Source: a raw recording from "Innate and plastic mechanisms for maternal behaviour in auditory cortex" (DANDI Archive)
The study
The authors imaged calcium in excitatory or inhibitory neurons of the auditory cortex of female mice during pure tones, recorded pup distress calls, and calls morphed to be faster or slower. They ask how much of the cortex's sensitivity to pup calls is innate and how experience with pups and oxytocin shape it.

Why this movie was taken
It is one of many recordings made at different stages of maternal experience; the same mouse also has a baseline recording. Mouse NV77 (C57BL/6) is a virgin female co-housed with a mother and litter while slowed pup calls were played, imaged in vivo 24 h after she first retrieved pups. Tempo-morphed pup calls (changed interval between syllables) were played during imaging; sound times are not stored. One grey two-photon panel shows a calcium indicator (type not recorded) in excitatory neurons; a cell brightens as calcium rises with firing. Excerpt of raw frames 1556-1789 of 2020, about 3.9 frames per second, 0 to 59.14 s. Running mean of 3 frames (0.8 s), slight smoothing, fixed contrast, no motion or bleaching correction. Scale and orientation unknown. The excerpt was not chosen for its content and may be uneventful.

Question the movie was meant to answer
Do excitatory neurons change their calcium signal while morphed pup calls are played, and which cells, when and how strongly?

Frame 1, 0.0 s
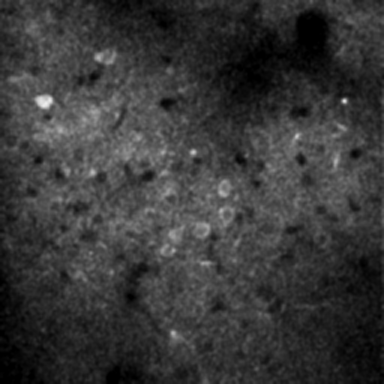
Excitatory neurons of the auditory cortex lie here within a mesh of their own dendrites and axons. Sound reaches them from the thalamus and from neighbouring cortical cells, while local inhibitory neurons, not imaged here, restrain their firing. Each spike opens voltage-gated calcium channels, and the indicator brightens as calcium enters, then fades over a second or so as pumps clear it. The experiment probes whether these cells respond to pup calls with altered syllable timing, in a virgin female that began retrieving pups a day earlier. In other work, such experience alters call responses, partly through oxytocin acting on inhibition.

At this moment only a few somata stand out. A loose cluster of about five near the centre shows bright cytoplasm around dark nuclei, the usual sign of an indicator kept out of the nucleus. One isolated soma is bright throughout, so it may be very active, or overfilled with indicator and perhaps unhealthy. Diffuse neuropil signal surrounds them, with short bright segments that are probably dendrites. Small dark gaps are probably vessels or unlabelled cells, and the broad dark region probably lies beneath a surface vessel. Resting brightness also reflects expression, so one frame cannot show who is firing.

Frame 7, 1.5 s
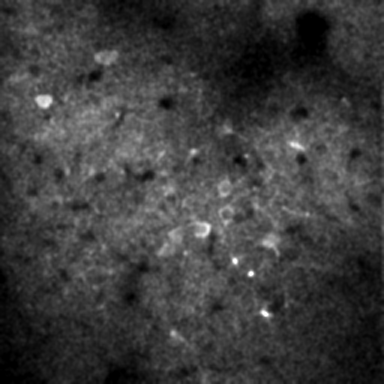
Calcium rises abruptly in one neuron's processes, then in other cells, so activity is sparse and staggered rather than one shared wave. Between 0.3 and 0.5 s three spots light up in a row below the central cluster. By 0.8 to 1.0 s a thin process joins the nearest spot to the neighbourhood of the lower ring-shaped soma, which barely brightens itself. The spots are probably stretches of one or a few dendrites or axons crossing the focal plane, with calcium entering during spikes or strong synaptic input. The lowest soma of the cluster brightens briefly at the same time. The process has faded by 1.5 s, and the spots have begun to.

As they fade, a second set takes over at 1.3 to 1.5 s: a neighbouring soma in the cluster shows a bright crescent, a soma with a side process brightens beyond the cluster, and so does an elongated body farther off. Vessels and unlabelled gaps keep their outlines throughout, so these staggered onsets are calcium entry rather than a change of depth. Without sound times, call-evoked and spontaneous activity cannot be separated.

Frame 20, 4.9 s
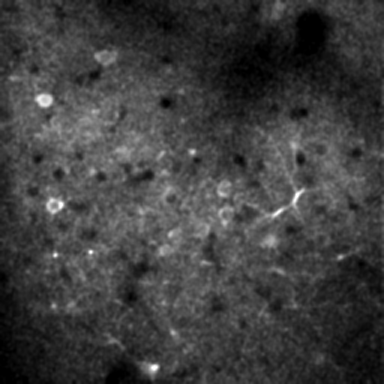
A small assembly of excitatory elements fires together, then activity passes to other cells. Between 1.5 and 3 s the soma with a side process and the elongated body farther off both brighten strongly, as the crescent-shaped cluster soma stays bright, a soma nearer the broad dark region glows and a short process with a bright tip appears. Fine neurites spread from the soma with the side process, as expected when spikes invade dendrites. That soma and the elongated body each lose half their signal within about 1.5 s of their peaks, a usual pace for calcium clearance plus indicator unbinding. A soma beside the dark vessel peaks near 2.6 s, and the lowest soma in the central cluster flares alone at 3.8 s, with a nearby process bright too.

From 4.4 to 4.9 s a branched dendrite lights up between the cluster and the fading elongated body, with no soma clearly attached. It probably belongs to a pyramidal cell outside the plane, carrying back-propagating spikes or a local dendritic spike. A ring-shaped soma far from the cluster and another soma near the edge have also brightened by 4.9 s.

The isolated bright soma barely changes, so its brightness probably reflects indicator loading or steady calcium. The staggered order could reflect different call tuning or spontaneous firing.

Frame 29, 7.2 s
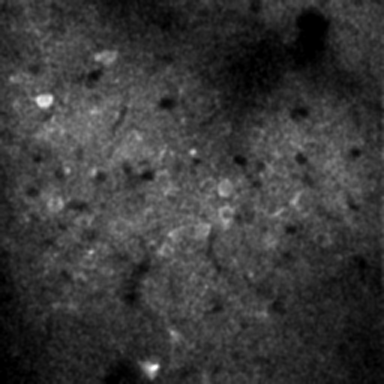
The active neurons and dendrites now mostly return toward baseline as pumps and exchangers clear calcium faster than new spikes bring it in. The branched dendrite is brightest from 4.9 to 5.1 s. Its finest branches are lost by about 5.6 s, while the thicker fork persists to 6.7 s and is faint at 7.2 s. Thin processes have more membrane per volume, so they can clear calcium faster, although a weaker signal also sinks into the neuropil sooner.

The ring-shaped soma far from the cluster dims by 5.9 s, partly recovers near 6.7 s, then drops by 7.2 s. That second rise probably reflects a few further spikes. Two point-like processes below it fade one after the other.

The row of three spots brightens again near 6.4 s, to about a quarter of its first rise, without its connecting process. All three spots moving together supports one cell or one bundle being weakly reactivated.

In the central cluster, a thin arched process between two somata becomes clearer from 6.1 s, only modestly. The soma near the edge stays bright, suggesting continued firing or high resting calcium. No new strong, shared response appears.

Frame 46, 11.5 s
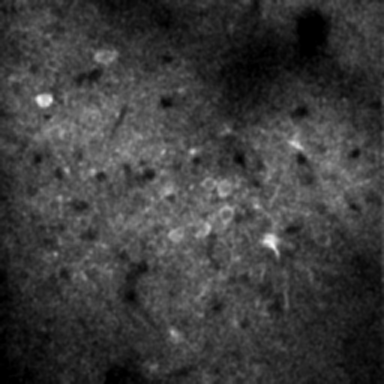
After about three seconds of relative quiet, the pair of elements that led the assembly near 2 s fires again. The quiet is broken only by small events: the far ring-shaped soma and the spots near it brighten again around 9.5 s, to about half their earlier level, and a spot beside the upper central soma appears around 10.0 s. The branched dendrite is faint at 7.9 s and lost by 8.7 s.

Then, from about 11.3 s, the soma with the side process flares from a dim haze, as expected from a burst of spikes. The elongated body farther off brightens with it, less strongly than before. Both sit exactly where they did near 2 s, so the same two elements are active, about ten seconds later. Thin, dendrite-like lines emerge beyond the soma, and a small ring beside the upper cluster soma becomes visible.

Such near-synchrony could mean a shared input, such as a call, or one cell's spikes spreading through its own branches. Vessels and dark gaps hold their outlines, so this is calcium entry rather than a depth shift.

The soma near the edge dims from 7.9 s and is almost lost by 11.5 s, so its earlier brightness was a long calcium transient rather than high resting calcium.

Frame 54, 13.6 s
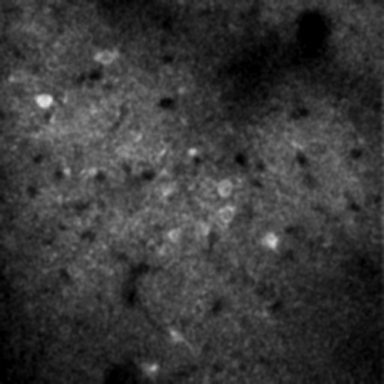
The neuron that had just flared now clears its calcium, its finer branches fading before its soma. At 11.8 s a thin neurite joins it on the side facing the central cluster, which supports spikes invading its own dendrites. That neurite and the long thin line beyond the soma are nearly lost by 12.5 s, while the soma and its thick process stay bright to 12.8 s and then drop by 13.6 s. Its distant partner also fades mainly after 12.8 s. The two lose half their signal in about 2 s, a similar pace, so both probably stopped firing at about the same time.

Other elements take over. A row of spots and a small soma with a process, on the far side of the cluster, brighten by 12.3 to 12.5 s and then weaken. The soma's rise is slight, probably only a few spikes. By 13.3 s a thin neurite emerges from a lower bright spot, and the soma near the edge is brighter again, at well under half of its earlier peak. These are probably new, separate bouts of firing.

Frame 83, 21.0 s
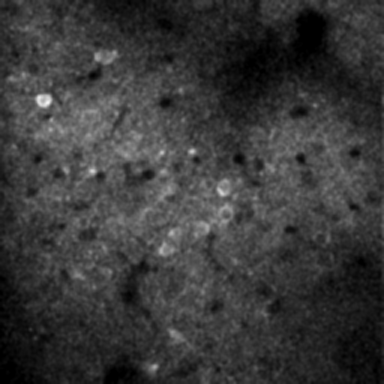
The neuron that flared at 11.5 s finishes clearing its calcium while activity moves to other cells. Its soma is dim by 14.8 s and nearly lost by 17.4 s, so no strong new burst refills it. At 16.1 s the lowest soma of the central cluster lights up as a sharp ring, together with a short branched process nearby. The process is gone by 17.4 s, a brief event in what is probably a dendrite of that cell or another one.

At 16.9 s the row of three spots seen at the start lights up again, all three together, at roughly two fifths of its first rise, and fades within a second. The same dendrites or axons are therefore reactivated by a weaker or shorter input.

The lowest soma fades unevenly to 19.7 s, then brightens again near 20.5 s. The soma near the edge also fades and returns by 21.0 s, which suggests renewed firing in both. The upper ring in the cluster brightens only modestly, at 18.4 s.

The isolated soma shows a dimmer centre inside a bright rim, which argues against indicator having filled its nucleus.

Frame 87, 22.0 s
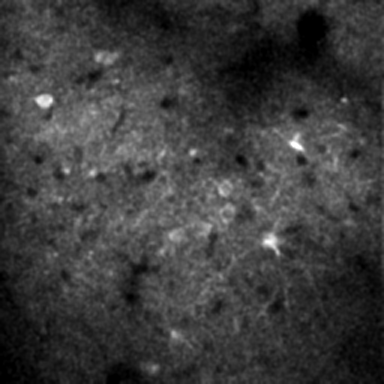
The same pair of elements beyond the central cluster fires together for the third time. Both emerge at 21.5 s and brighten through 21.8 to 22.0 s. One is the soma with the thick process, now with a thin neurite reaching toward the cluster. The other is the compact, branched body farther off, either a thick dendrite or a soma cut at its edge. Their positions are unchanged from the events near 2 and 11.5 s.

The soma's onsets are now spaced by about 9.7 and 10.2 s. Such even spacing suggests an outside timer, such as a regularly repeated call, although a slow internal rhythm could do the same and sound times are missing. Other elements that joined near 2 s, such as the crescent-shaped cluster soma, stay dim, so the pair is the reliable core of a more variable group. In other work on auditory cortex, repeats of one sound also recruit varying sets of neurons (PMC12685297).

More fine dendrites show by 22.0 s, as expected if spikes invade the arbors. The lowest cluster soma has already faded from its own brief transient, while the upper rings stay steady.

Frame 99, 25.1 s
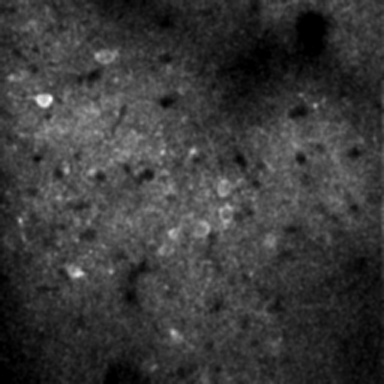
The paired neuron and its distant companion now clear their calcium, at different rates. Fine dendrites are mostly lost by 22.5 s. The distant branched body is faint by 23.0 s and nearly gone by 23.6 s, losing half its signal in about 1 s, whereas the soma takes nearly 2 s, loses its thick process by about 23.6 s and still glows weakly at 25.1 s. After the events near 2 and 11.5 s the two faded at similar rates, so thickness alone does not explain the difference. More likely the companion fired fewer spikes this time, or stopped sooner, which would suit two separate cells or compartments.

Meanwhile, other cells take over. A short process beside the upper cluster rings flashes from 23.0 to 23.6 s and is gone by 24.1 s, probably a brief dendritic or axonal event. The soma on the far side of the cluster that brightened slightly at 12.5 s then rises abruptly at 24.1 s and stays bright to 25.1 s, suggesting a new burst. It lags the pair by over two seconds, so it probably did not share their trigger. The lower cluster rings change only modestly.

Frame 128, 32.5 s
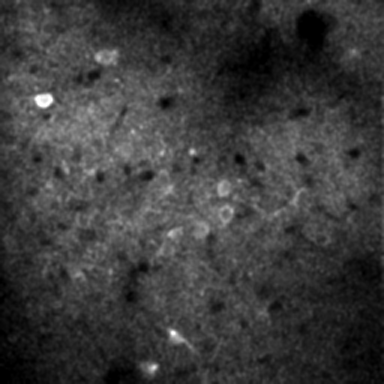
The far-side soma fires on well beyond its first burst: its calcium climbs from 25.1 s to a peak near 27.6 s, bright enough to saturate the display, then falls, with a small renewed rise near 30.2 s, and is almost lost by 31.7 s. A rise this long suggests repeated spikes adding calcium faster than pumps remove it.

Near its peak, the row of three spots flares strongly again, with its thin process running toward the lower ring-shaped soma, which itself barely changes. It follows weaker events at 6.4 and 16.9 s. The process is gone by 28.7 s, while the spots linger to 30.0 s.

From about 29 s the isolated soma, steady until now, brightens abruptly and stays high through 32.5 s. It is therefore not merely loaded with indicator: it can respond, and probably fires for several seconds here.

By 31.2 s the soma near the edge that fired at 5 s flares again with a thin neurite reaching it, while another long neurite lights briefly beside the dimmed far-side soma. By 32.5 s the spot with the tapering process brightens as a soma, and the branched dendrite of 4.9 s reappears, faintly. The pair of 11.5 and 22 s stays dim, so it skips its expected turn near 32 s.

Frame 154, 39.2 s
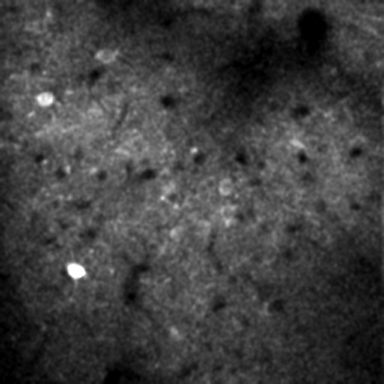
The far-side soma that climbed to 27.6 s now fires again and produces the strongest, longest calcium rise so far, probably from a prolonged burst of spikes. Back to a faint haze by 35.8 s, it is clearly bright at 36.9 s and saturates the display at 38.1 s, when thin neurites stand out on opposite sides. That spread fits spikes invading its dendrites. By 39.2 s the neurites have nearly gone but the soma remains saturated, so its true peak and early decay are hidden.

Earlier, the forked dendrite fades by 33.5 s. The soma with the tapering process rebrightens at 34.8 s, as a beaded neurite lights up with a thin strand running toward it. They may belong to one cell, as both rise together and lose half their signal in about a second. A soma beyond the upper vessel flashes at 35.8 to 36.1 s.

The isolated soma holds its raised calcium to about 36 s and returns to its old level by 38.7 s, the end of a firing episode lasting roughly eight seconds.

From about 37.5 s the tissue is displaced slightly sideways, and probably a little in depth, so newly visible faint spots at 39.2 s are weak evidence of firing. The elongated body's modest rise, without its partner soma, suggests that the two can be active separately.

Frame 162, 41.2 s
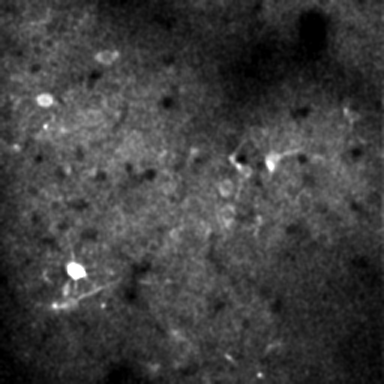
Several separate excitatory neurons and processes raise their calcium almost together, in the broadest event so far. Between 39.2 and 40.5 s most cells stay quiet, and the elongated body beyond the cluster fades from its small rise. By 41.0 s a nearby soma lights up with a tapering dendrite, while a small ring-shaped soma and angular neurites brighten beside a dark gap. Scattered processes and spots appear too, including far from this group. The slight sideways displacement that began near 37.5 s has not visibly worsened, so calcium entry explains this better than a sudden change of depth.

The saturated neuron hides any new burst in its soma. Below it, a spot brightens by 39.9 s and a long neurite follows by 41.0 s, perhaps another cell's dendrite.

The set active here is not the one that fired at 11.5 and 22 s: the soma with the side process is still dim. The timing alone is therefore weak evidence for a ten-second repeat, since different cells are being counted. Two readings remain open: a sound that recruits different neurons on different trials, or an unrelated burst of local network activity.

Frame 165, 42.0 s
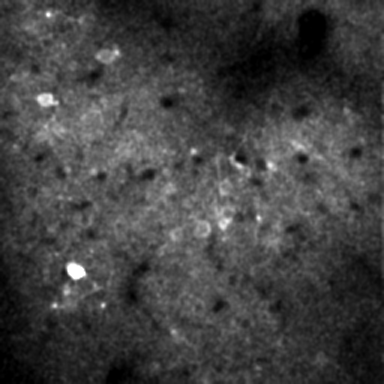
Activity passes within about a second from one set of neurons to the next. The soma beyond the dark gap loses its tapering dendrite and most of its body by 41.7 s, leaving a small spot at 42.0 s. It halves in about 0.8 s, no faster than the brief flashes of the soma beyond the upper vessel or the soma with the tapering process, so ordinary calcium clearance after a short burst is enough to explain it.

As it fades, a compact soma just below the lower ring of the upper pair brightens, with a straight neurite running up past both rings, probably its apical dendrite carrying the same spikes. The crescent-shaped cluster soma beside it begins to rise, and so does the elongated body farther off. The isolated soma gains a bright spot at its side, which could be a process of its own or of a neighbour.

Fixed landmarks such as vessels and dark gaps keep the same outlines as at 40 s. The tissue is still slightly displaced, so faint new lines should be read with care, but the bright somata with attached neurites are new calcium entry. The saturated neuron stays saturated.

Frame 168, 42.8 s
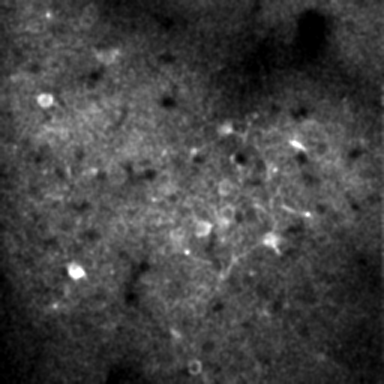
The assembly that fired near 2 s fires again, making this the broadest event of the movie so far. The soma with the side process, only a haze at 42.0 s, brightens to 42.8 s as a forked neurite becomes traceable almost back to it, consistent with spikes invading its dendrites. Its usual companion, the elongated body beside a dark gap, rises with it from about 42 s, the pair's fourth clear joint event. This time the wider group returns too: the crescent-shaped cluster soma, the soma near the broad dark region and the short process with a bright tip, each in the same place as before.

So many matching parts make a chance depth shift a poor explanation, since a shift would not select the same cells that fired when the tissue was steady. The slight displacement persists and may expose some fine neurites. A ring that appears far below the cluster at 42.2 s probably fires too, as it behaves like a short transient.

The pair's onset comes about 20.5 s after its previous one, twice the earlier ten-second spacing, which strengthens the case for a regular input that sometimes fails to recruit it.

The saturated neuron begins to dim by 42.8 s, and spots and neurites below it fade.

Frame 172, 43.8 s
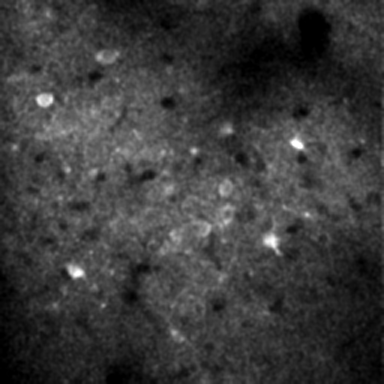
The soma with the side process fires strongly enough to reveal its own arbor. It brightens further to about 43.3 s while the forked neurite becomes continuous with it and a second process extends from the opposite side toward the upper cells. Calcium rising together in a cell body and several attached branches fits spikes invading the dendrites, and supports the earlier link between this soma and the fork. The fork weakens by 43.5 s and is nearly lost by 43.8 s, while the soma and its stubby process stay bright, as expected if thin branches clear calcium faster.

The rest of the assembly separates by duration. The elongated companion stays bright, whereas the crescent-shaped cluster soma and the spot with a short neurite dim within about a second, and the ring far below vanishes by 43.3 s. The shorter signals probably reflect fewer spikes. The tissue begins to relax toward its earlier position only near the end of this interval, which may trim some fine lines but hardly explains such different fates in neighbouring cells.

The formerly saturated neuron shrinks and dims modestly, consistent with slow clearance after its long burst.

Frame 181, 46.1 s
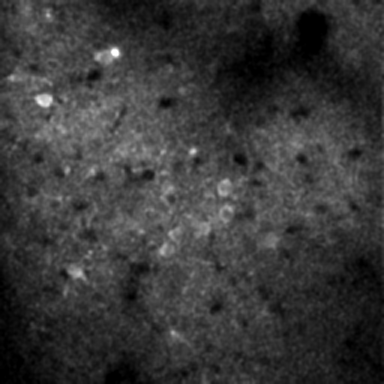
The assembly now clears the calcium from its burst. The soma with the side process dims steadily from 44.0 s, loses its stubby process by about 45.1 s and is only a haze by 46.1 s. A two-second decline, process before soma, fits extrusion after firing stops. Its elongated companion fades less evenly, recovering slightly near 45.1 to 45.3 s before it is lost, so a few extra spikes may contribute. The formerly saturated neuron also dims clearly, completing a much slower recovery consistent with its larger calcium load.

New activity is small and local. At 44.3 to 44.5 s the row of three spots brightens weakly, and the compact soma below the lower ring, active at 42 s, rises again and then fades while the ring itself stays the same. It is therefore a separate neighbour. From 45.1 s a spot beside the far ring-shaped soma near the isolated cell grows intensely bright while that soma changes little, suggesting calcium entry in a dendrite or another cell. The lowest cluster soma brightens slightly by 46.1 s, perhaps from weak firing, as the tissue has settled back to its earlier position.

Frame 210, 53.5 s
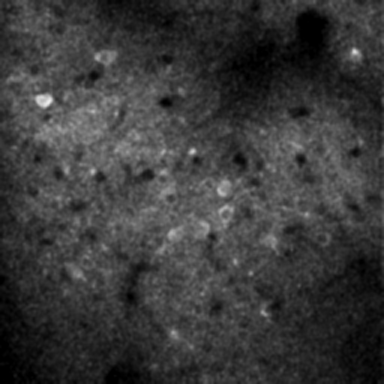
The neuron that saturated near 38 s fires another strong burst, then clears its calcium. It had dimmed by 46.1 s but saturates again by 47.4 s, with a neurite lit on each side, as expected when spikes invade the dendrites. The neurites are mostly lost by 48.6 s, while the soma declines steadily and is a faint haze by 53.5 s. Saturation ends within about two seconds, against five before, so this burst probably loaded less calcium. The spot beside the far ring-shaped soma fades by 48.4 s and flares once more near 49.2 s while that ring persists, supporting a separate process.

At 52.2 s the row of three spots flares strongly, again with a thin process curving past the lower ring, which does not brighten. It is the fourth clear event, after about 1, 16.9 and 27.6 s. The repeat strongly suggests the same dendrites or axons, but the uneven spacing does not fit a simple timer.

From about 52.6 s the soma with the side process and its companion brighten together, only weakly, about ten seconds after their last joint onset. A soma beyond the upper vessel, the one that flashed at 36 s, peaks near 53.3 s.

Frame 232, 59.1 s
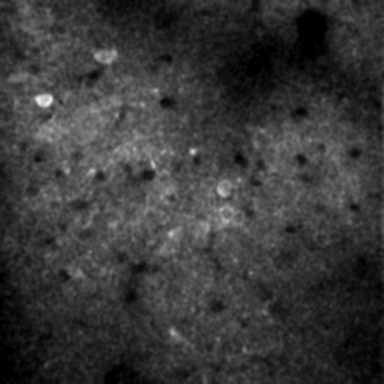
The network is mostly quiet, with calcium clearing from recently active cells, until a small new event near the end. The soma beyond the upper vessel dims sharply by 54.5 s and is lost by 55.3 s, so its rise at 53.5 s was brief. The row of spots fades by 55.3 s, and the soma with the side process, after its weak rise, fades more gradually.

The neuron that twice saturated for seconds weakens further to about 55 s, brightens slightly by 57.3 to 58.1 s, then dims again by 59.1 s, probably a few spikes rather than another burst.

Between 58.1 and 58.9 s a ring-shaped soma that had been almost invisible lights up against the side of the lower ring of the upper pair, together with a long thin process well below the cluster. The ring's abrupt onset fits a burst in a neuron that was silent for most of the movie, although a slight depth change may help reveal it. Both are fading by 59.1 s, when a short process lights up beside another dark gap.

Overall, the movie supports sparse, staggered firing with a few repeating elements. Without sound times, it cannot show which responses the morphed calls evoked.

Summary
Excitatory neurons of the auditory cortex fire when thalamic and cortical input overcomes local inhibition. Spikes admit calcium, the indicator brightens, and pumps and exchangers then clear it. Here, small sets of cells flare and usually lose half their signal within 0.5 to 2 s, while the upper rings of the central cluster stay almost constant. A soma with a side process and an elongated body farther off fire together with onsets near 1.7, 11.4, 21.6 and 42.1 s, and weakly at 52.6 s, but not near 32 s. Near 2 and 43 s a wider assembly joins them. A row of spots lights up clearly near 1, 16.9, 27.6 and 52.2 s, and faintly at 6.4 and 44.4 s. One far-side neuron climbs over several seconds to 27.6 s, saturates the display from 38.1 to about 43 s and again at 47.4 s. An isolated bright soma is steady except for raised calcium from about 29 to 38 s. The broadest activity, from 41 to 43.5 s, involves at least two successive sets of cells. The tissue is slightly displaced from about 37.5 to 45 s, which makes faint lines there uncertain, but not the main events. A last small event comes near 58.5 s.

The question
The movie answers this partly. Excitatory neurons clearly change calcium during a recording in which morphed calls were played. The strongest examples are the far-side neuron (24-31, 36.9-46 and 47-52 s), the soma with the side process and its companion (about 2, 11.5, 22 and 43 s), and the row of spots. Strength can be ranked only roughly, because the brightest cells saturate the display. The pair's five onsets fall within about 0.2 s of a 10.2 s grid, with one turn missed. That is unlikely by chance, although the pair was chosen after its repeats were noticed, so it is a good candidate for a response to a regularly repeated sound. In another recording of the same field in this mouse the same two elements fire together again, at looser spacings of roughly 10 to 20 s. Overall activity shows no ten-second rhythm, and most cells follow their own times. The movie cannot show that any change was evoked by calls, or that call tempo mattered, since sound times are missing. In other work, call responses in auditory cortex rose before virgins began retrieving and fell 24 h after onset (PMC8387235), but this movie alone cannot show an effect of experience.

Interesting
1. One soma and a distant elongated body repeatedly fire together on a near ten-second grid, with a wider assembly joining only twice. A regular sound that recruits a reliable core and a variable surround would explain it, as in other work where repeats of one sound activate differing ensembles (PMC12685297). A slow internal rhythm is the alternative. The recurrence is secure, the cause is not. The body also brightens without the soma near 39 s, which favours two cells or separate compartments. Sound timestamps and volumetric imaging would test this.

2. The row of spots and its thin process recur at uneven intervals while the adjacent ring-shaped soma barely changes. They are probably dendrites or axons of an out-of-plane cell, or possibly sites of local dendritic spikes. I am fairly sure of the recurrence and unsure of the source. Sparse labelling, with soma and branches imaged together, would test this.

3. One far-side neuron produces three long, very large transients while nearby rings stay quiet. This could reflect bursting, selective tuning or weak local inhibition, though indicator level may exaggerate the difference. The quiet rings are not simply unresponsive: in the other recording of this field the lower one flares brightly. I am confident of the events, not the cause. Targeted electrical recording during repeated calls, with inhibition manipulated, would help.

